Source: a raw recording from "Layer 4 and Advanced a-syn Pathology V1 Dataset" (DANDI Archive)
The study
Alpha-synuclein preformed fibrils, which seed Lewy-like aggregates, were injected into mouse primary visual cortex (V1), and neuronal calcium was imaged there in living mice: layer 4 at 3-6 months, and Thy1-jRGECO1a mice at an advanced stage, 11-13 months.

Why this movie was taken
It is one of many recordings, collected to follow V1 activity with and without visual stimulation; nobody chose it for what it shows. Mouse 1165, 12 months after injection; the file does not say whether it got fibrils or was a control. Two-photon imaging of jRGECO1a, a red calcium indicator in excitatory neurons that brightens when they fire; it does not label aggregates. Left: fluorescence. Right: same field, dF/F against each pixel's 30th percentile, 0% (black) to +34% (white); fine speckle is noise, embossed edges are tissue motion. The run is labelled DG, read as drifting gratings; stimulus times are not stored. Clip 0-59.6 s, 150 frames, 0.4 s apart, each averaging 4 raw frames (10 Hz), from raw frames 491-1090 of 1500. Frames were rigidly aligned (largest shift 9 px) and smoothed in time and space, so brief or small events may be blurred. Bleaching not corrected. Scale not recorded; view may be rotated or mirrored.

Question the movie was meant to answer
Which neurons, if any, change in calcium during this run, when, and are any changes shared across the field?

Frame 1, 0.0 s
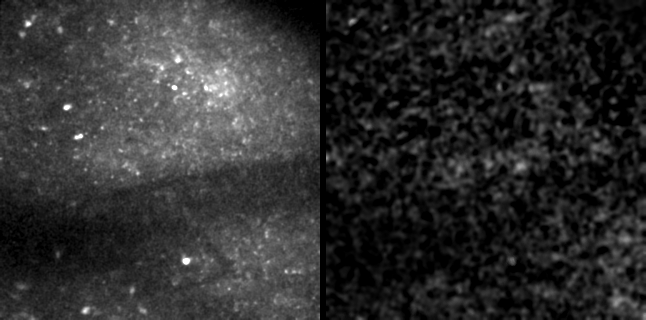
Excitatory neurons of mouse V1 are being read out here through jRGECO1a: spikes open voltage-gated calcium channels, calcium binds the indicator, and fluorescence rises within tens of milliseconds and decays over several hundred, so activity appears as transient brightening. In healthy mouse V1, drifting gratings drive sparse, orientation-selective subsets of these cells, while arousal and locomotion shift activity more broadly. The study asks whether seeded alpha-synuclein pathology alters such activity late on, but this mouse's treatment is unknown and aggregates are unlabelled.

The tissue shows mostly diffuse, finely grained signal, probably neuropil (dendrites and axons), with few clearly outlined cell bodies. A broad dark band crosses it, most likely the shadow of an overlying blood vessel absorbing light. Most of the small, very bright spots are near-black in dF/F, so their brightness is not a current calcium rise; they could be indicator accumulated in lysosomes, as is known in Thy1-jRGECO1a mice (PMC6181368), lipofuscin in an ageing brain, or bright processes.

The network sits slightly above baseline, by about 5% averaged over the tissue. Only faint, weak patches stand out, notably in the neuropil bordering the vessel shadow and at the far lower corner beyond it; a single frame cannot separate low-level activity from slow bleaching. No neuron is convincingly active yet.

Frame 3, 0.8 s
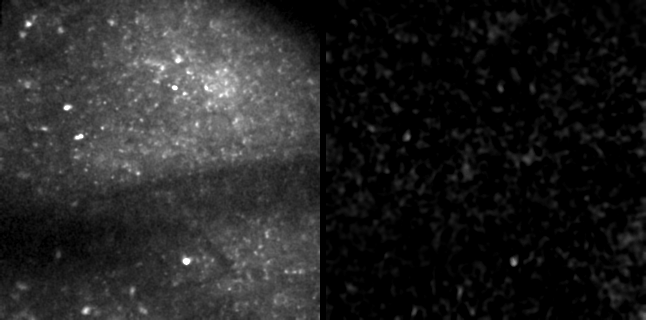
The neuropil settles close to baseline over this interval. Mean tissue fluorescence falls from about 5% above baseline at 0.0 s to about 1% at 0.8 s, and the weak patches beside the vessel shadow and toward the lower corner fade with it. Noise alone would not lower the mean over the whole field, so this fits dendrites and axons clearing calcium after a small shared rise that began before the clip, since jRGECO1a decays over several hundred milliseconds. The raw detail stays equally crisp, which makes a focus shift less likely.

One compact bright body below the vessel shadow strengthens modestly in dF/F, having been faintly above noise at 0.0 s. At least one other bright spot, above the shadow, also shows a small rise by 0.8 s. Sharp, bright structures respond strongly to slight shifts in position or focus, so tissue motion is at least as likely as calcium entry. No cell body shows a convincing transient.

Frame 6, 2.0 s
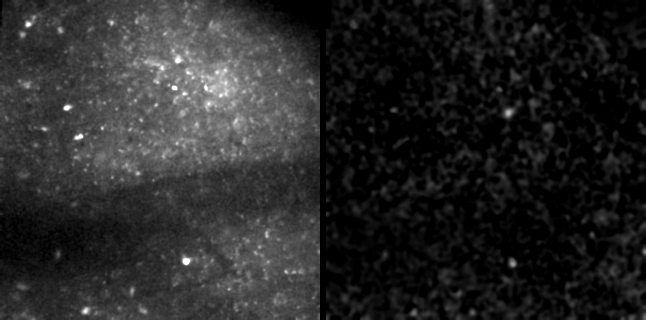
A small structure within the neuropil above the vessel shadow, just below the cluster of bright puncta, gives the clip's first good candidate for a local calcium rise. It emerges faintly at 1.6 s and is the strongest dF/F signal at 2.0 s. No standing bright body lies there and there is no paired dark edge, so motion explains it less readily than it did the earlier spots. Its small, compact form suggests a dendrite or axonal varicosity, perhaps a dendrite cut in cross-section, rather than a clear cell body.

The surrounding neuropil also brightens weakly and broadly at 1.2 s, mainly above the shadow and at the lower corner beyond it, then largely subsides by 2.0 s. This could be shared low-level input or a small focus change. The bright body below the shadow stays modestly elevated throughout, without a clear transient.

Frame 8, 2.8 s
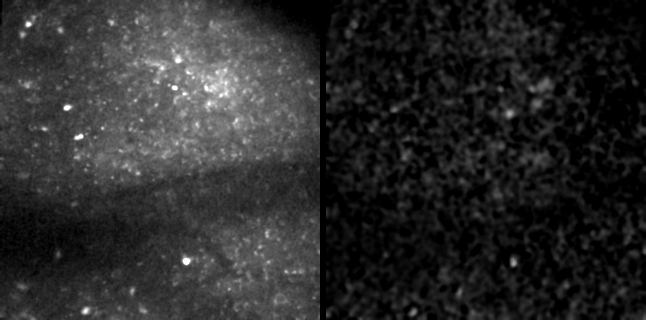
The compact structure below the bright puncta holds its calcium signal through 2.4 s and begins to dim at 2.8 s. Elevated for about 1.2 s, it behaves like a real local transient in one neurite or small process. That outlasts the decay expected after a single spike, so several spikes could be involved, although temporal smoothing also stretches it.

As it fades, neighbouring neuropil becomes active: two broader, softer patches appear at 2.8 s within and just beside the brightest cluster, where raw fluorescence also looks slightly higher. They could be dendrites or out-of-focus cell bodies of other neurons, but in a single frame a small focus shift remains possible. The neuropil above the vessel shadow also lifts weakly, with less change below it, so the rise is not uniform across the field. This could be modest shared input, but it is no larger than the earlier fluctuation at 1.2 s. The bright body below the shadow remains modestly elevated without a clear transient.

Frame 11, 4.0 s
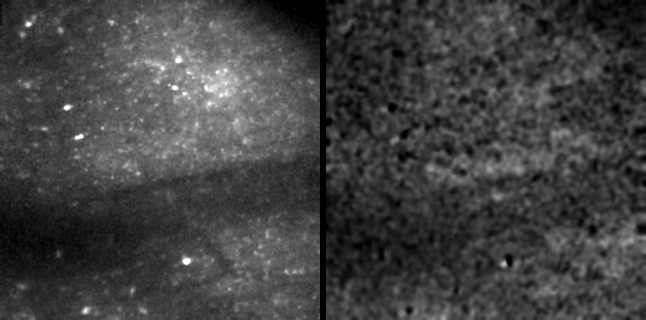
The neuropil brightens across the whole field, building from 3.2 s, reaching about 12% above baseline at 3.6 s and persisting at 4.0 s. It is larger and longer than the fluctuation at 1.2 s, and it now involves tissue on both sides of the vessel shadow, notably along its upper border and toward the lower corner. Shared input or an arousal change could raise calcium in many dendrites and axons together. Raw detail is still crisp at the peak, which supports a real calcium rise.

The tissue also moves, however: the bright body below the shadow gains paired bright and dark edges that reverse by 4.0 s, several standing puncta turn dark, and detail begins to soften at 4.0 s. Displacement or defocus could therefore shape the later part of the rise; locomotion could cause both, but is not recorded here. This makes motion the likelier explanation for that body's earlier elevation.

The two patches in the bright cluster persist through 3.6 s and merge into the background by 4.0 s, strengthening the case for a local transient. Another small spot at the shadow's edge appears at 3.2 s and is weaker by 4.0 s, probably a neurite.

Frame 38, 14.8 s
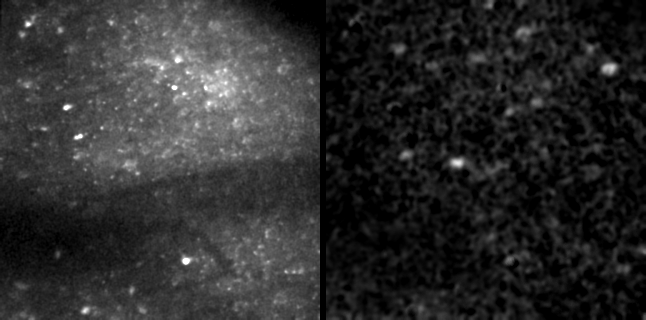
A sparse set of V1 neurons or thick processes fires strongly at 6.4-8.0 s, the clearest cellular activity so far. A soft-edged body beside a standing punctum, far from the bright cluster, climbs about 50% above its surroundings at 6.8-7.2 s and brightens plainly in raw fluorescence. A second site, below the cluster and trailing a faint process, rises about 30%, and a third nearby peaks earlier, at 6.4 s. Two of the three stay raised for about 2 s, so trains of spikes are likely. All have faded by 9.2 s.

Other cells follow. A patch near the dark tissue edge is active at 10.8-11.2 s and again at 14.8 s, one beyond the shadow peaks at 14.0 s, and one at the shadow's upper border is strong at 14.8 s. Their staggered timing and lack of paired edges fit spiking calcium better than motion.

The neuropil rises across the field near 6.0, 7.6 and 10.8-12.0 s and returns to baseline by 13.2 s. Detail is crisp at 7.6 s, when fluorescence is about 13% up, so shared input is the better explanation there; the sparse firing might be grating-driven, but stimulus times are missing. Motion does intrude at 4.4-4.8 s, when detail softens and tissue toward the dark edge drops below baseline.

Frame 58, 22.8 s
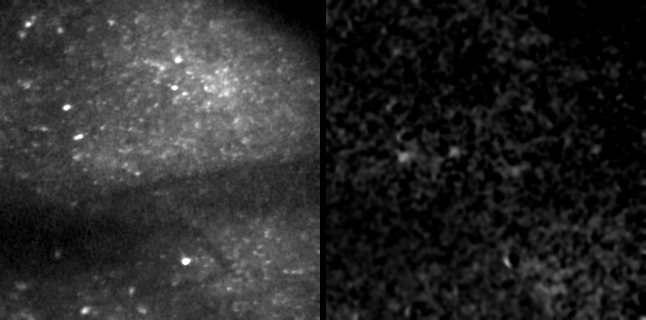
The cell or thick dendrite at the shadow's upper border fires twice in this interval. It peaks at 15.2 s, is quiet by 16.8 s, begins to rise at 18.8 s, peaks again at 20.0 s at nearly 30% above its surroundings and fades at 20.4 s. Its return to the same place, in excess of the field-wide rise around it, makes calcium entry likely, though motion may inflate its size. A neighbour near the tissue edge, only faint at 14.8 s, also peaks at 20.0 s.

The neuropil rises across the field at 15.6 s, by about 8%, and at 19.6 s, by about 15%. With the earlier rises near 3.6, 7.6 and 11.2 s, these fall about 4 s apart, as repeated gratings could produce. The larger one is partly motion: raw detail smears and standing puncta darken as it peaks. Tissue toward the dark edge then falls below baseline at 20.8-21.6 s while the opposite side stays raised, which fits tissue shift or tilt. A patch above the shadow at 21.2-21.6 s is doubtful as calcium, because one appeared in the same place during the similar lopsided drop at 4.8 s.

By 22.8 s the network is nearly quiet, with two weak patches near the border; one matches a site active at 14.8 s.

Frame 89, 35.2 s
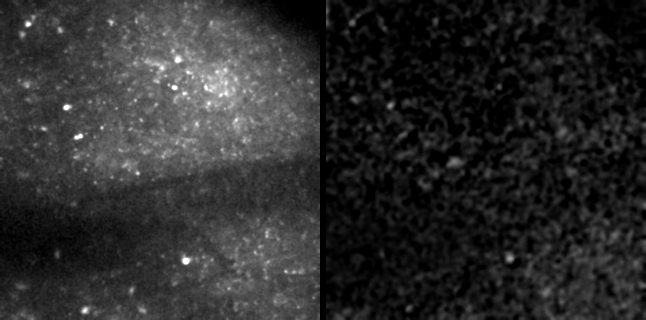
The local network cycles through three shared rises separated by deep quiet. The neuropil brightens across the field at 23.6 s by about 15%, at 27.6 s by about 10% and at 31.6-32.0 s by about 11%, continuing the spacing of roughly 4 s. At 23.6 s smeared detail and paired edges show strong motion. At 27.6 s the detail is as crisp as in quiet frames, so a shared calcium rise is the better explanation. At 32.0 s detail softens somewhat, so displacement or focus probably adds to it.

Individual cells or thick dendrites fire within and between these rises. The one near the dark tissue edge that was active at 10.8 and 14.8 s fires alone at 29.2-29.6 s, in an almost silent field, which favours spiking calcium. By 31.2 s three others are raised before the shared peak: the recurrent border cell, a small spot below the bright puncta and an elongated patch in the bright cluster. The border cell is strongest at 31.6 s, is gone by 32.8 s and returns weakly at 34.8-35.2 s; the other two lie near sites active at 2.0-2.8 s.

By 33.2-33.6 s most tissue sits at or below baseline, with only weak recovery by 35.2 s.

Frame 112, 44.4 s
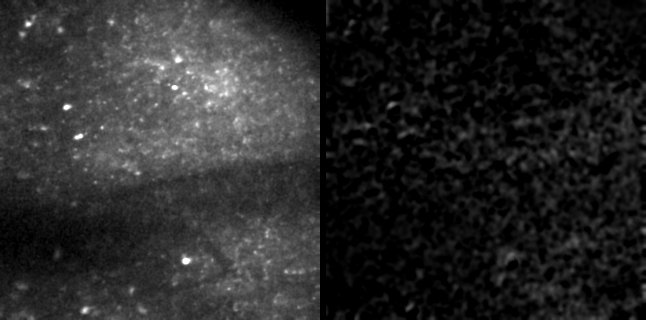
A compact V1 neuron or thick dendrite above the vessel shadow gives this interval's strongest local signal. It reaches about 24% over its surroundings at 35.6-36.0 s, as the neuropil rises across the field by about 11%; detail softens at 36.0 s, but the cell has no paired edges. The whole field then falls to or below baseline by 36.8 s.

The next shared rise, near 39.6 s, carries two sites along the shadow's border: the recurrent cell and a second one farther along it. The second dims by 40.4 s and the recurrent cell by 40.8 s. The recurrent cell returns at 43.6-44.0 s, at about the same modest strength, within another neuropil rise of about 8%. Detail is crisp at 39.6 s, so shared input is more likely there than defocus, and the spacing near 4 s continues.

At 41.6-42.8 s the tissue moves: puncta smear into streaks, the bright body below the shadow gains paired edges, and tissue toward the dark edge drops below baseline. An elongated patch beside the bright puncta at 41.6-42.0 s is uncertain, although the same place was weakly raised near 14 and 17 s. By 44.4 s only weak, diffuse signal remains, slightly stronger toward the lower corner.

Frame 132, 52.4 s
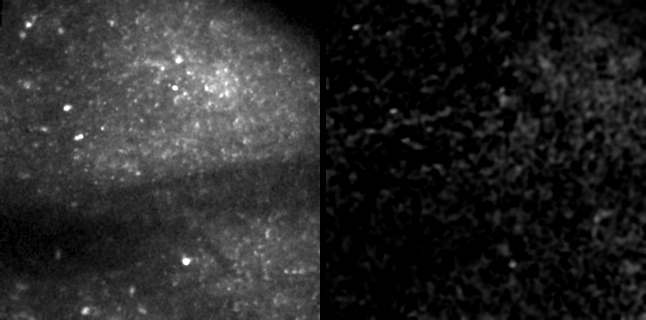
Separate V1 neurons or thick dendrites fire in successive episodes split by a deep quiet at 48.8 s, when almost the whole field sits at baseline. The strongest lies in the tissue beyond the vessel shadow and reaches about 25% over its surroundings at 47.2-47.6 s, while a weaker site in the bright cluster, active earlier at 2.8-3.6 s, rises with it. Both stand within a neuropil rise of about 10%. The recurrent border cell takes no clear part.

After the quiet, two patches near the dark tissue edge come first: one, faint at 49.6 s, is strong at 50.0-50.4 s and gone by 50.8 s, while its neighbour is strongest at 50.4 s. Their staggered timing in weak surroundings favours spiking calcium over a common movement.

The neuropil rises again across the field at 51.6-52.0 s, by about 10%. The brightest border site here is the one farther along the shadow that joined the recurrent cell at 40.0 s; the recurrent cell is only weakly raised. Faint sites also appear near the bright cluster and beyond the shadow. Raw detail stays crisp at the peak, so shared calcium explains the rise better than defocus. It falls quickly by 52.4 s, least on the cluster side; thin edges elsewhere show some movement.

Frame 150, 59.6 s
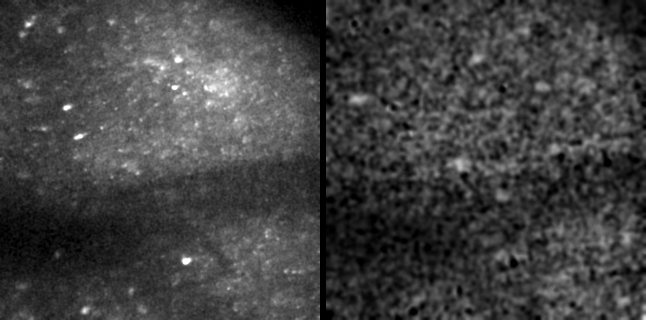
Several V1 neurons or thick dendrites fire from near-silence at the end of the clip, giving the most isolated group activity so far. At 56.8-57.2 s almost the whole field sits at or below baseline. By 58.4 s three compact sites are raised by roughly 20-30% over surrounding neuropil that stays dark: the recurrent cell at the vessel shadow's border, already faint at 58.0 s, another nearby along that border, and an elongated process beside the bright puncta. A fourth, farther from the cluster, appears by 59.2 s. Such isolated rises, the recurrent cell and the process also brightening in raw fluorescence, strongly favour spiking calcium over movement.

The diffuse neuropil rises later, by about 11% at 59.6 s. Standing puncta stay dark, but the finer detail remains as crisp as in quiet frames, so shared calcium input explains this rise better than defocus. An earlier surge at 55.6 s, also crisp, carried the recurrent cell and several sites around the cluster, including ones active at 31.2 and 35.6 s, then collapsed by 56.4 s. Overlapping but different sets of cells thus join successive episodes about 4 s apart; whether gratings, arousal or a-syn pathology shapes them cannot be settled without stimulus times.

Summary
V1 excitatory neurons admit calcium when they spike, brightening jRGECO1a; diffuse neuropil signal pools many dendrites and axons. Here compact sites, probably cell bodies or thick dendrites, fired intermittently against a neuropil that rose and fell every 4 s.

The strongest local activity came at 6.4-8.0 s, when one body rose about 50% over its surroundings and another about 30%. Other sites peaked near 14-15, 29.6 (one cell, field quiet), 36, 47.4, 50 and 58.4 s. One site at the vessel shadow's upper border recurred, with clear peaks near 15, 20, 31.6 and 58-59 s and weaker ones near 35.6, 40, 44 and 55.6 s.

The neuropil rose across the field near 3.6, 7.6, 11.2, 15.6, 19.6 s and so on to 59.6 s, by about 8-15%, with an extra rise at 6.0 s. Motion or softened detail accompanied some surges, especially 19.6, 23.6, 32 and 36 s, but detail stayed crisp at others (7.6, 27.6, 39.6, 51.6, 55.6, 59.6 s). Cause and a-syn effect remain unproven.

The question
Largely answered. Yes, some neurons or large processes change. The best evidence is the body at 6.8 s, the recurring border site, and the isolated sites at 14.8, 29.6, 50.0-50.4 and 58.4 s. Few cell bodies are resolved, so identity is uncertain.

Changes are also shared: at the surges checked, nearly all tissue on both sides of the shadow rose together. Smearing, paired edges and lopsided drops at 4.8, 20.8-21.6 and 41.6-42.8 s do implicate movement there. Responses to particular gratings cannot be established without timing.

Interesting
1. The shared rises keep a 4.0 s period throughout, while frame-to-frame displacement and raw detail show no such period, so movement is an unlikely source. The same period appears in another run of this mouse labelled DG and, more weakly, in DG runs of two other mice, but not in the two spontaneous runs examined (this mouse and one other). Repeated gratings are therefore the likeliest driver. In mouse V1, neuropil responses to gratings are known to be more reliable than those of nearby cells (PMC5519560). Stimulus light leak seems unlikely: at 59.6 s dim and bright tissue both rise by about 9%, whereas added light would lift dim tissue more. Align with stimulus logs, running and pupil to confirm.

2. Different cells join different cycles. The border site is strong in some and weak or absent near 7.6, 27.6, 47.6 and 51.6 s, while the 6.8 s body fires in one cycle only. This could be orientation tuning, adaptation or state-dependent firing. I am confident of the variation, not its cause. Subtract surrounding neuropil and sort responses by grating direction.

3. Standing puncta lack matching calcium transients and stay dark during surges such as 59.6 s. Lysosomal jRGECO1a, documented in these mice (PMC6181368), is the simplest explanation, with lipofuscin another; a link to pathology is speculative. Test with spectral imaging, lysosomal and phospho-synuclein staining, and comparison of fibril and control mice.

